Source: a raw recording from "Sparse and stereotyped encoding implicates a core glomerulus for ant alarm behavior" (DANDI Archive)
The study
The authors image the antennal lobe, the brain's first smell centre, in living clonal raider ants (Ooceraea biroi) while giving alarm pheromones, general odorants or a paraffin oil control. They ask how alarm pheromones are represented across glomeruli and how alike this is between individuals.

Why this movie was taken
It is one of many recordings, from the set imaging one lobe with alarm pheromones; it was not chosen for what it shows and may be uneventful. A worker 97-104 days into adulthood expresses GCaMP6s in olfactory sensory neurons (ObirOrco-QF2, 15xQUAS-GCaMP6s); their axons brighten as calcium rises. 3% 4-methyl-3-heptanol is given from 2.3 to 7.3 s. Right antennal lobe; up is lateral, right anterior, though the picture may be rotated or mirrored. Left: fluorescence, dim planes brightened. Right: rise over the first two volumes, black 0% or less to white +150%; falls are not shown. Each frame is a maximum projection of 8 planes, 15 µm apart, at 35-140 µm depth, so depth is lost. 40 frames, about 1.2 s apart, 0-47.18 s; 0.385 µm per pixel. Sideways shifts were corrected per plane; movement or depth drift can still cause speckle, patches or bright edges on the right. Bleaching was not corrected.

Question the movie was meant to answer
Does fluorescence in the antennal lobe change around the odour, and if so where, when and for how long?

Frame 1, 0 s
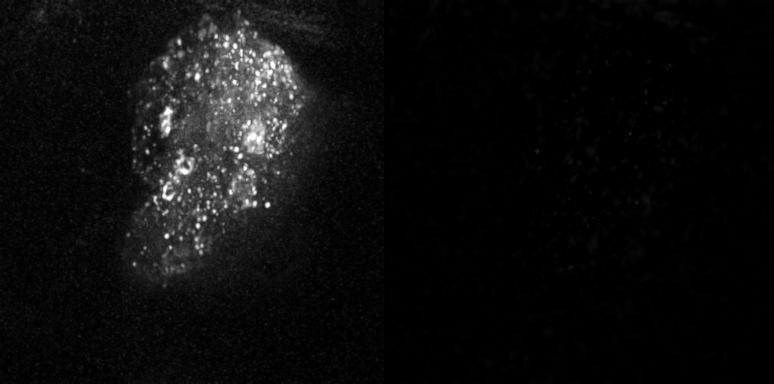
The antennal lobe receives the axons of olfactory sensory neurons, whose cell bodies lie in the antenna. Odorants open receptor channels built from a tuning receptor plus Orco. The resulting spikes travel to the lobe, where calcium enters the axon terminals and triggers transmitter release. In insects generally, neurons with the same receptor converge on one glomerulus, so an odour's identity is carried largely by which glomeruli respond; clonal raider ants have about 500. GCaMP6s here reports the sensory input, not the projection neurons or local interneurons that process it. The test is whether 4-methyl-3-heptanol, an alarm pheromone, excites a few glomeruli or many, and how long calcium stays raised.

The odour has not yet arrived, and the terminals are at rest. Resting GCaMP6s already outlines the lobe, with dense puncta, a few brighter patches and two small rings toward the probable posterior side. The puncta are probably axonal swellings or indicator aggregates, and the rings may be terminals around a glomerular rim. These differences need not mean activity, since expression and axon density also set resting brightness. The nearly black change map is expected, because this volume is part of its own baseline; its faint specks show no glomerulus-shaped rise.

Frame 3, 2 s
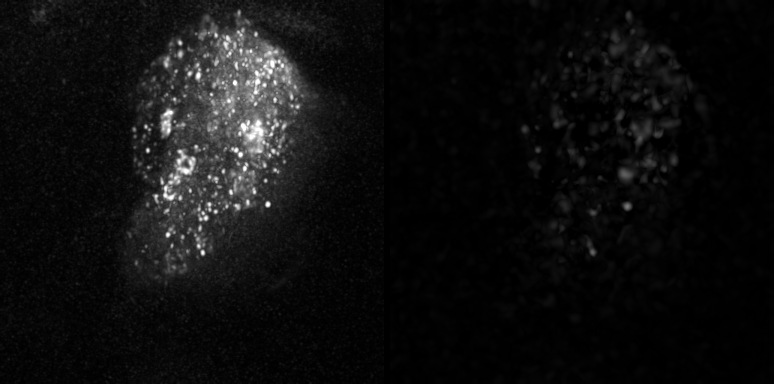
The brain probably shifted slightly in depth as the odour valve opened, so this volume does not yet show a clear sensory response. The more posterior-medial of the two rings has broken into puncta, the anterior bright patch has changed outline, and small rises are scattered across most of the lobe among unchanged or darker places. Terminals of one receptor type firing together should instead brighten a whole glomerulus while its anatomy stays the same. The ring's loss fits a glomerular rim now cut at another level.

The movement could come from the ant's muscles or from pulsation of the brain; the movie cannot say which. This is also the first volume outside its own baseline, so more contrast is expected. A few rounder rises in the anterior-central lobe could be early calcium entry, since the pheromone starts at 2.3 s, but its travel to the antenna leaves little time. Activity would have to grow in the same places in the next volumes.

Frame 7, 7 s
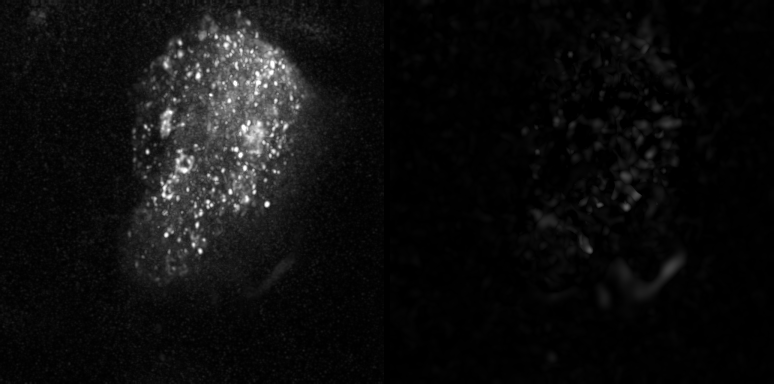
The antennal lobe shows no clear glomerular response during the 5 s of pheromone delivery. The rounder rises in the anterior-central lobe, which I left open as early calcium entry, stay weak and change shape instead of building; the small spot near the anterior-medial edge was already raised at 2 s and does not grow. Both now look more like displacement than odour-driven firing.

Tissue movement continues and probably accounts for the largest changes. At 6 s a branching streak crosses the anterior-central lobe, then is gone one volume later, while at 7 s a curved band appears medial to the lobe, beyond the main field of labelled terminals. Neither has a glomerulus's shape or persistence. They may be tracheae, tissue boundaries or muscle shifting through the imaged planes.

The quiet terminals do not yet mean that the pheromone fails to excite them. In a later study of this species, the same kind of recording takes the first five volumes as baseline and measures peak responses over volumes 9-14 (PMC11265976), so odour may still be reaching the antenna. Weak or deeper input could also be hidden by movement.

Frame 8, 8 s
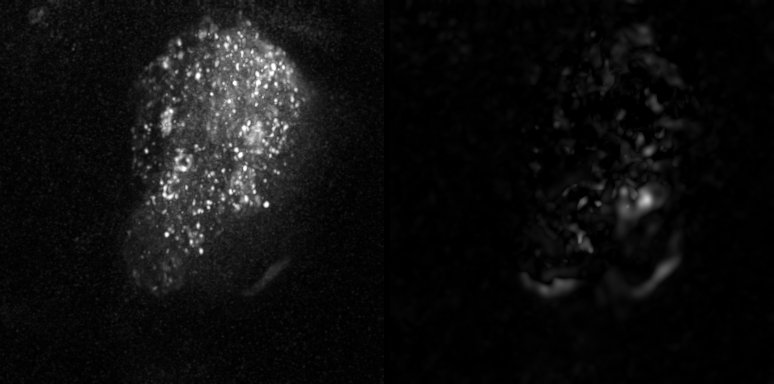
A patch of axon terminals near the anterior-medial edge of the lobe may now be taking in calcium, about a second after the valve closed. A compact, roughly glomerulus-sized rise replaces the weak angular specks there, and the terminals next to it also look brighter in the fluorescence. It is the first rise with the size and strength expected if sensory neurons sharing a receptor fired together. A late start could mean slow odour arrival or an off-response, and I cannot tell which.

Movement remains a serious alternative. The lobe's posterior-medial margin appears to have shifted outward, leaving a new rim of apparent increase, and the curved band beyond the medial edge persists, so it is not as transient as I suggested. The patch also spreads softly into dim tissue at the lobe's edge, where a small displacement gives a large fractional change. Calcium should decay over seconds in this place, without following the rims.

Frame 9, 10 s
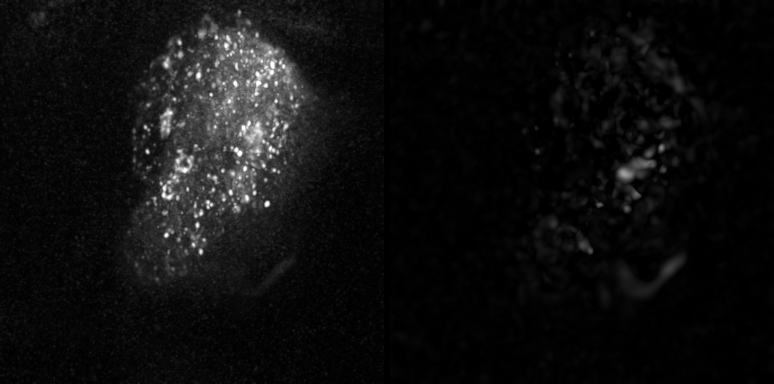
A group of sensory terminals in the central-anterior lobe probably begins to take in calcium by 10 s, about 2 s after the valve closed. A compact rise appears farther inside the lobe than the edge patch, more lateral and posterior, with an elongated arm toward the anterior edge. The arm and a small spot beyond its anterior end are now roughly 30% brighter in the fluorescence than they were during delivery. The surrounding puncta lie much as they did at 7 s, when these terminals were dim, so terminals moving through the imaged planes explain the rise less well. Most of the lobe shows only scattered weak specks, with no sign of broad recruitment.

The rise near the anterior-medial edge did not behave as lingering calcium should, so my tentative reading of it as sensory firing is now weaker. Most of it is gone one volume later, whereas GCaMP6s usually takes a second or more to fall even halfway after strong activity. The rim at the posterior-medial margin disappears in the same interval. A partial return of the lobe from its displacement would explain both. The curved band beyond the medial edge persists, dimmer, so the tissue has not fully settled.

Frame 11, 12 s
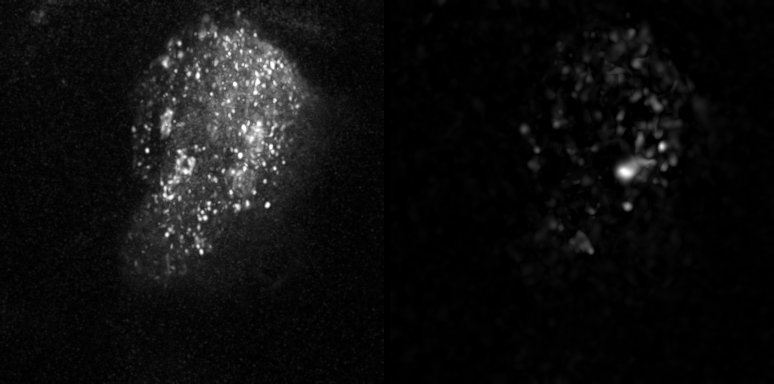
The same sensory terminals are still taking in calcium at 12 s, and a response to the pheromone is now the best explanation. The core holds its place and roughly doubles its rise over two further volumes, becoming rounder, while its anterior arm and the spot beyond it stay about 40% brighter than during delivery. Together they form a curved strip some 20 µm long, which could be terminals along the rim of one glomerulus or in a few neighbouring ones. Meanwhile the curved band beyond the medial edge almost disappears, so this rise does not follow that displacement.

The rise continues about 5 s after the valve closed, but that is not unusually late. Peak responses in this species are measured over volumes 9-14 of such recordings (PMC11265976), and this is volume 11. When this ant received the same odour again, the arm's site also stepped up at volume 9, though more weakly. An off-response or spontaneous firing is therefore less likely, though not excluded.

The core is less secure than the arm, because in that repeat it was already bright as the valve opened; movement alone can brighten it. Across the rest of the lobe, no other comparably strong rise appears.

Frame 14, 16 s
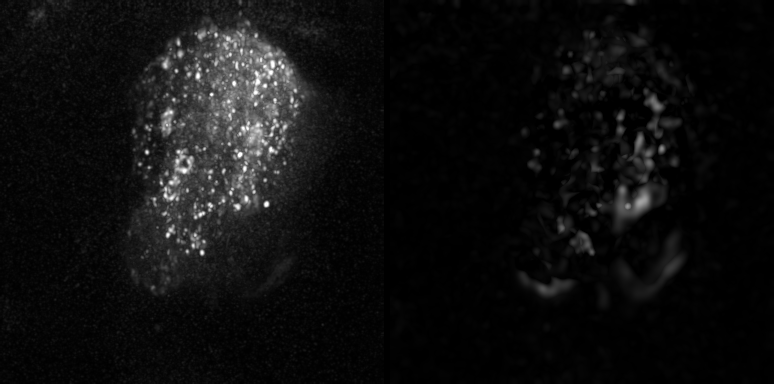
The brain is now probably rocking, but a calcium rise persists beneath the movement. The central-medial core fades at 13 s as the anterior-medial patch reappears; at 15 s the two swap back, and by 16 s the core has broken up while the edge patch returns larger. GCaMP6s normally decays too slowly to switch so fully between volumes, so terminals entering and leaving the imaged planes explain this flicker better than firing does. The arm and the spot at its anterior end do not join the alternation. They stay some 30-45% brighter than during delivery through 15 s, and about 15-25% brighter at 16 s.

At 16 s the edge patch comes back with the posterior-medial rim and the curved band beyond the lobe, the combination seen at 8 s. The arm is brighter now than it was in that similar position at 8 s, which displacement alone would not predict. Elsewhere the sensory axons show only small, scattered changes, so the probable pheromone response stays confined to this one group of terminals.

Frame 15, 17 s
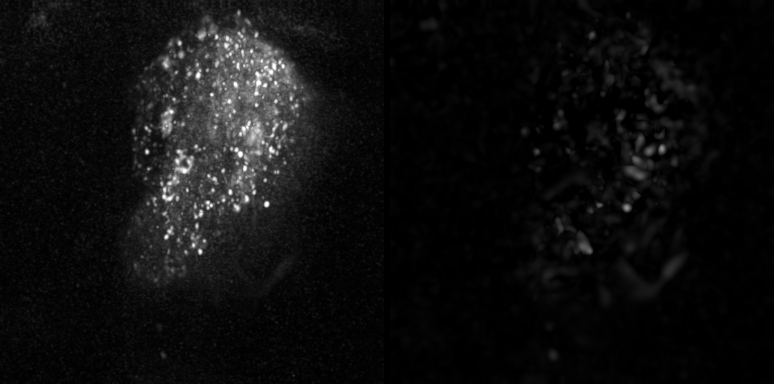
The sensory terminals near the anterior-medial edge lose their large apparent rise within one volume, so movement remains a better explanation there than pheromone-driven calcium. GCaMP6s that had reported strong firing at 16 s should still be partly raised about 1.2 s later. Instead the diffuse patch is gone, leaving mainly one small punctum that was already visible inside it, and the posterior-medial rim nearly vanishes with it.

The tissue does not simply rock between two positions: the curved band beyond the lobe stays while the patch and rim go, and the central-medial core does not return in its earlier strong, compact form. The tissue probably deforms unevenly, or moves during the volume so that planes imaged at different moments catch different displacements.

The arm and the spot in the central-anterior lobe remain roughly 20-25% brighter than during delivery. The puncta around them lie much as they did at 7 s, when both were dim, so their calcium is probably still raised about 10 s after the valve closed, though past its peak.

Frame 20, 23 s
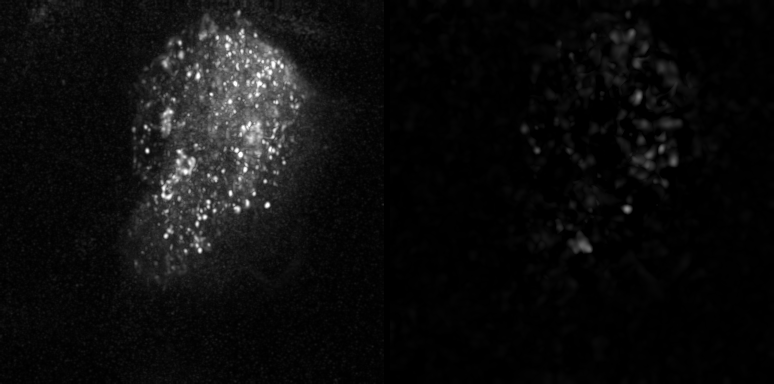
The central-anterior sensory terminals stay raised to 23 s, about 16 s after the valve closed, as a slowly fading response would. The arm and its anterior spot remain roughly 10-45% brighter than during delivery in every volume. Odour lingering at the antenna could keep the neurons firing, or calcium could be clearing slowly; this recording cannot tell which.

Movement still reshapes what is seen. The rise at 18 s lies about 3-4 µm anterior to the 12 s core; it is more diffuse along the arm at 19 s, becomes a streak and breaks into weak specks by 23 s. The core's own site is no brighter than it was during delivery, so it does not fire again here. The strong curved band at 18 s and its near absence at 19 s show that the band cannot account for the rise.

The anterior-medial patch reappears for one volume at 21 s, alongside the central streak, so the alternation I described at 16 s is not strict. Its rapid loss still argues against strong firing. A punctum at that edge and the posterior-medial wedge stay raised throughout, probably because the tissue settled slightly away from its baseline position; lasting calcium in a few terminals is less likely.

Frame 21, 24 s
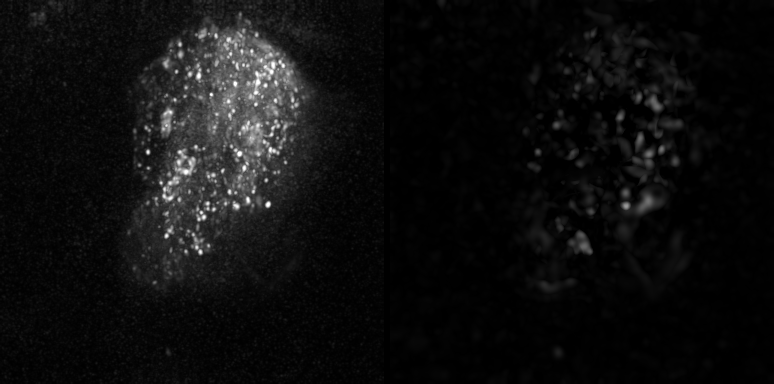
The antennal lobe has probably shifted again, about 17 s after the valve closed; no new group of sensory axons seems to start a late response. The anterior-medial patch returns within one volume, and the posterior-medial rim and the curved band beyond the lobe come back with it. This is the same set seen at 8 s and 16 s. Sensory terminals firing on their own would not brighten a boundary outside the main labelled field, so shared displacement explains all three more simply.

The patch is an irregular smear along dim tissue at the lobe's edge, and a second spot now sits just lateral to the lasting punctum. Some activity at the edge patch cannot be excluded. If calcium did enter strongly there, some of the rise should outlast the rim and band in the next volume.

In the central-anterior lobe the small rises change shape with the movement, but the arm and its anterior spot are still about 15-30% brighter than during delivery. The earlier response has therefore probably not ended, and it has not spread to other glomeruli.

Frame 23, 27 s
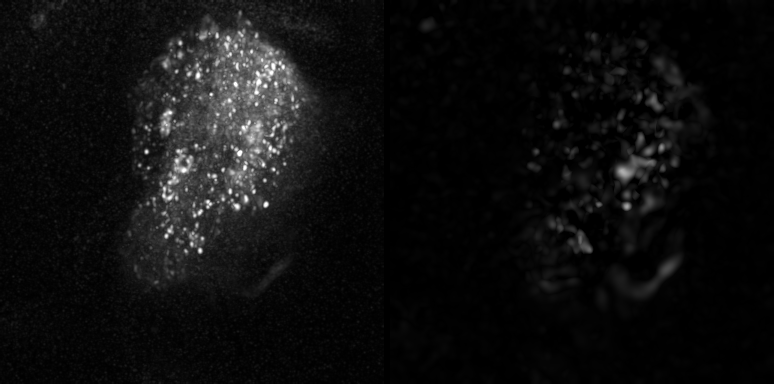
The central-anterior sensory terminals brighten again by 27 s, about 19 s after the valve closed. The core returns within one volume at the place it held at 12 s, rounded and with its weaker anterior arm, while the arm and its far spot reach about 37% above their level during delivery. The arm and spot never fell back to that level, so this could be firing that continues or waxes again while odour lingers. The core's sudden return is harder to credit, because the curved band beyond the lobe strengthens in the same volume and now stands out in the fluorescence too. Movement has probably brought the core back into the imaged planes, although spontaneous firing there is possible.

The anterior-medial patch fails to settle the test I set at 24 s. It persists at 25 s along with the rim and band, then weakens without vanishing by 27 s as the rim fades and the band grows. This slower decline would suit GCaMP6s better than the earlier abrupt losses, but gradual tissue drift could produce it as well. No broad recruitment of glomeruli appears.

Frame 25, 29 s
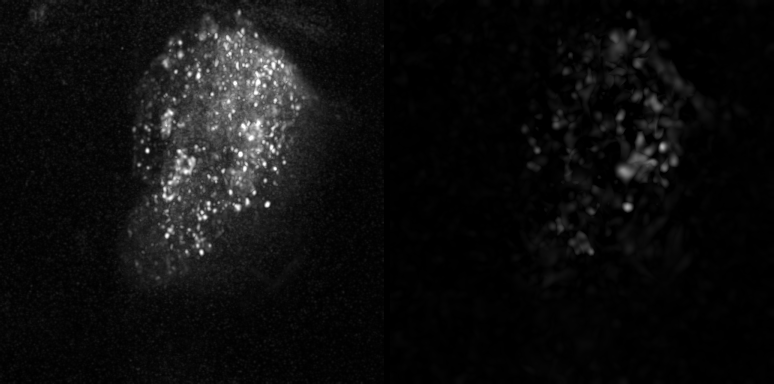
The central-anterior sensory terminals stay raised about 22 s after the valve closed. The arm is still about 30% and its anterior spot nearly 40% brighter than during delivery at both 28 and 29 s, while the curved band beyond the lobe almost vanishes by 28 s and stays faint. That separation weakens my use of the band as evidence of movement at 27 s, since the band moves at least partly on its own.

The core stays bright at the same place, dimming slightly at 28 s before recovering, while its arm broadens and nearby puncta strengthen. Continued firing of one or a few receptor types would hold it there, but so would terminals settling at a slightly different depth. Faint streaks along the anterior edge and a new diffuse rise at the lateral end show that displacement continues.

The anterior-medial patch is still weak at 28 s and gone by 29 s, leaving its punctum. Its decline over several volumes could fit decaying calcium, though drift remains equally plausible. No broad pheromone response appears.

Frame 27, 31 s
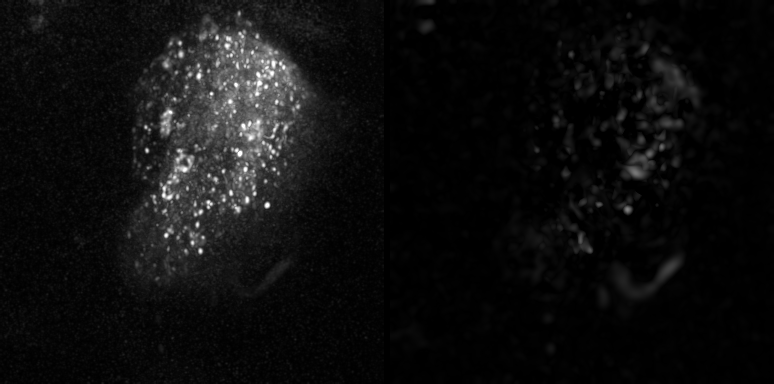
The brain probably moves again between 30 and 31 s, about 24 s after the valve closed, while the earlier calcium rise begins to fade unevenly. The curved band beyond the medial edge returns within one volume, strongly enough to see in the fluorescence, and a blurred spot appears well outside the lobe, posterior-laterally. Sensory terminals cannot explain changes so far from the main labelled field.

The central-medial core loses its brightest spot by 30 s, and the compact rise left at 31 s lies about 4 µm farther anterior, in the inner arm. This is different tissue, so it is not the core shrinking. The arm and its anterior spot weaken over the two volumes but remain about 15-25% brighter than during delivery. Slow decay of GCaMP6s fits the arm and spot, while puncta rearranging across the lobe favour terminals leaving the imaged planes at the core.

A diffuse rise grows from the earlier streaks along the anterior-lateral edge over two volumes. Slow calcium entry is possible there, but its soft outline at a dim boundary better fits displacement. The band now returns without the anterior-medial patch, so the two are not a fixed set, as I implied at 24 s.

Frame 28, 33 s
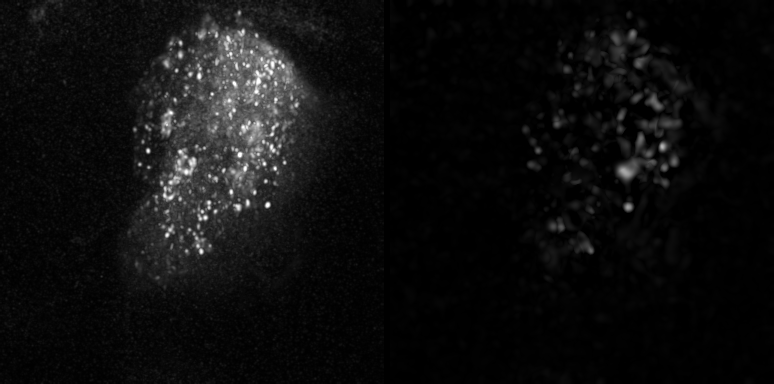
The brain has probably shifted again about 25 s after the valve closed, and the central-anterior sensory terminals are still raised. The core brightens within one volume, at the same place it held at 12, 27 and 29 s; the compact rise at 31 s lay about 4 µm farther anterior and was not the same terminals. Its return in place would suit renewed calcium entry, but so sudden a change fits the core coming back into the imaged planes at least as well. The arm and its anterior spot remain some 20-40% brighter than during delivery, so some of the pheromone's effect probably lasts.

The curved band vanishes in the same interval and the anterior-lateral rise fades, while separate puncta strengthen anterior to the core and along the posterior edge, and patches strengthen at the lateral end. In the fluorescence, a bright cluster just lateral to the core becomes more diffuse, as a depth change would produce. The scattered puncta do not merge into whole glomeruli, so a broad late pheromone response remains unsupported.

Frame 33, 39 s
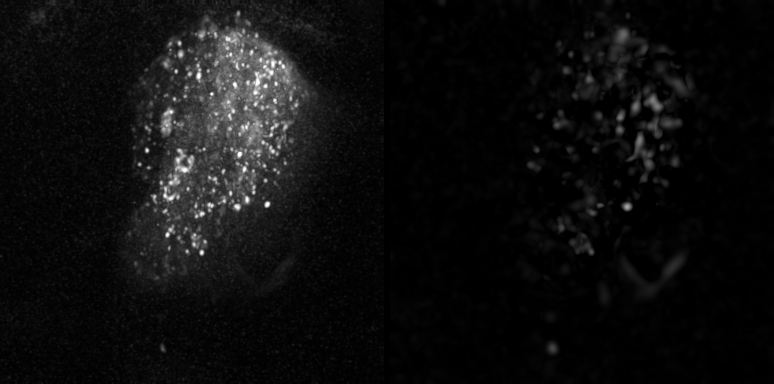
The calcium rise in the central-anterior sensory terminals has largely faded by 39 s, about 32 s after the valve closed. The arm falls from some 20% above its level during delivery at 34 s to about that level from 35 s, and its anterior spot declines more slowly, to some 10-15% above at 39 s. This slow, local decline without spread is how a sparse response to the pheromone would end. The core behaves differently: it disappears within one volume at 34 s, faster than GCaMP6s normally decays, which supports terminals moving out of the imaged planes.

The lobe then seems to settle near a position slightly different from baseline. A narrow streak and neighbouring puncta in the central-anterior lobe weaken at 35 s, return at 36 s and hold nearly the same shapes through 39 s. Continuous weak firing could sustain them, but their fine, irregular outlines do not fill glomeruli, so lasting displacement is likelier.

By 39 s the curved band has reappeared strongly, now V-shaped, with a spot far medial to the lobe, while the pattern inside hardly changes. These outside structures, perhaps muscle or trachea, can therefore move separately; I was wrong to treat the band as a sign that the whole brain had shifted.

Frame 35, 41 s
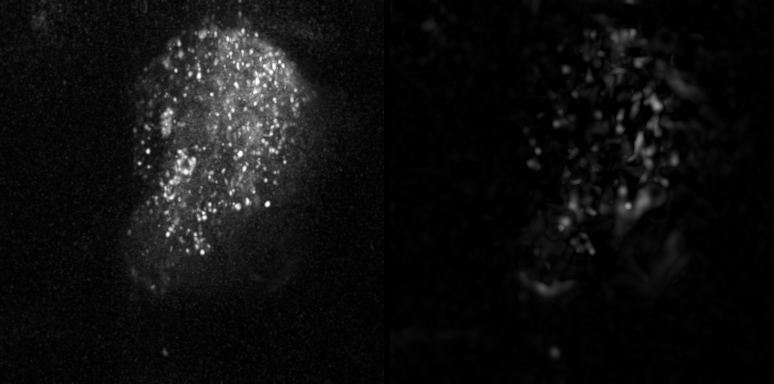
The medial edge of the antennal lobe probably deforms again by 41 s, about 34 s after the valve closed, while its central sensory terminals stay much as they were. The anterior-medial patch returns as a forked, diffuse smear around the lasting punctum. It comes with the posterior-medial rim, which appeared faintly at 40 s and is stronger now, and in the fluorescence that margin lies slightly farther outward. Terminals filling with calcium could brighten the patch but would not push the margin out, so a shared displacement is simpler. Weak firing within the patch cannot be excluded.

The central-anterior streak and its neighbouring puncta keep almost the same outlines, so the movement seems local. My 39 s view that the lobe had settled therefore holds only for its interior. Beyond the edge, the V-shaped band nearly vanishes at 40 s and returns fainter and broader, again out of step with the patch. No whole glomerulus brightens in the centre.

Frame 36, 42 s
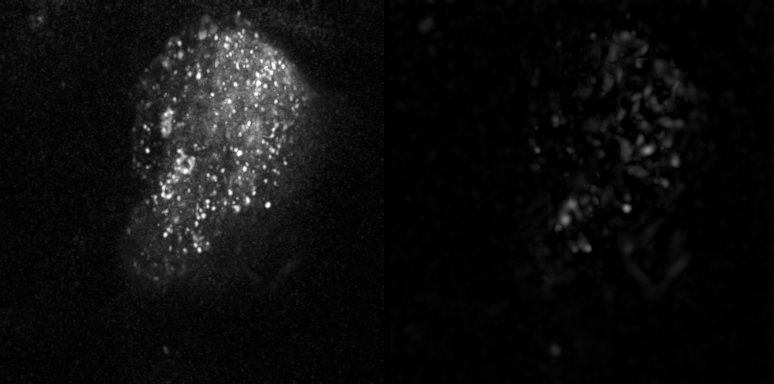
The antennal lobe probably relaxes from its 41 s deformation about 35 s after the valve closed, with its central-anterior sensory terminals close to their level during delivery. The anterior-medial patch and posterior-medial rim both disappear within one volume, leaving the lasting punctum, and in the fluorescence the medial margin dims with them. Strongly raised GCaMP6s should have lingered, so this joint loss supports displacement.

The interior moves too. The central-anterior streak that had held since 36 s breaks up, and a compact spot with neighbouring patches replaces it, so my view that the interior had settled was premature. Continuous weak firing at the streak is now less likely.

Toward the posterior-medial lobe, separate spots now look like one bent rise. A few terminals could be taking in calcium there, but puncta nearby change outline at the same time, which fits rearranged tissue better. The V-shaped band beyond the edge becomes sharper as the patch vanishes, again moving separately.

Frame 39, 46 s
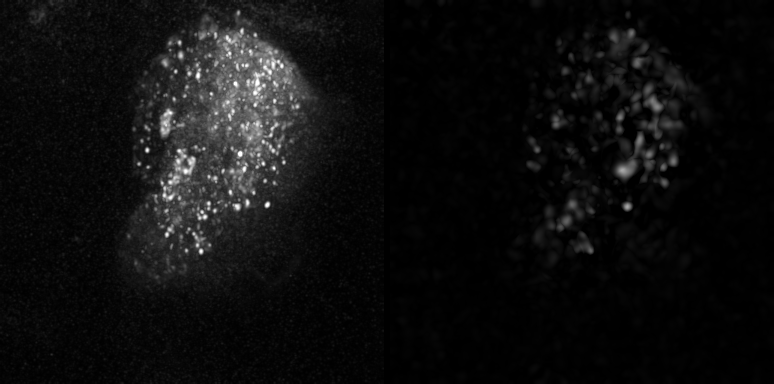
The antennal lobe is probably still rocking about 39 s after the valve closed, and the bent posterior-medial rise is unlikely to be a few terminals taking in calcium. It splits into weaker spots at 44 s, as the V-shaped band fades and the posterior-medial rim appears. It reforms at 45 s with a strong band, then splits again at 46 s as the band vanishes. Terminals firing independently need not follow structures outside the lobe, so the band and interior do sometimes move together.

The central-medial core reappears within one volume at 46 s, rounded and roughly glomerulus-sized, at the place it held at 12 s. Its repeated return to this site leaves spontaneous firing of one receptor type possible. However, the arm beside it, which was raised from 10 s to the early thirties, stays within a few per cent of its level during delivery, nearby puncta strengthen, and the resting ring looks less open. A depth change that brings the core back into the imaged planes is likelier than a new response to the pheromone.

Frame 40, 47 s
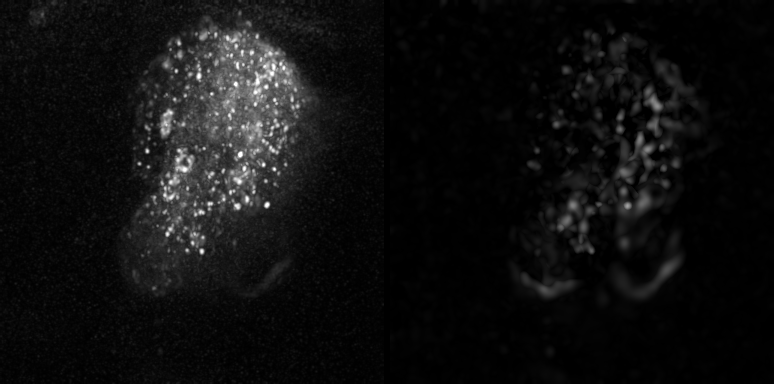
The antennal lobe ends the recording with another displacement, about 40 s after the valve closed, not with a burst of sensory input. The central-medial core loses its bright, rounded form within one volume, leaving irregular fragments and part of its anterior arm. Its average rise falls by only about 40%, which decaying GCaMP6s could do in 1.2 s, so its changed shape is better evidence for movement than its speed.

The anterior-medial patch returns as a soft smear around the lasting punctum. With it come the posterior-medial rim and the curved band beyond the edge, both also visible in the fluorescence, and the resting ring looks open again. A depth change joins these events more simply than several groups of axons switching at once.

This trial therefore shows one probable, sparse response to 4-methyl-3-heptanol: the central-anterior terminals that rose between 8 and 10 s and faded over the next 25-30 s. The core and the edge patch are too tied to movement to count as separate responses, and weak or brief calcium entry elsewhere could be hidden by it.

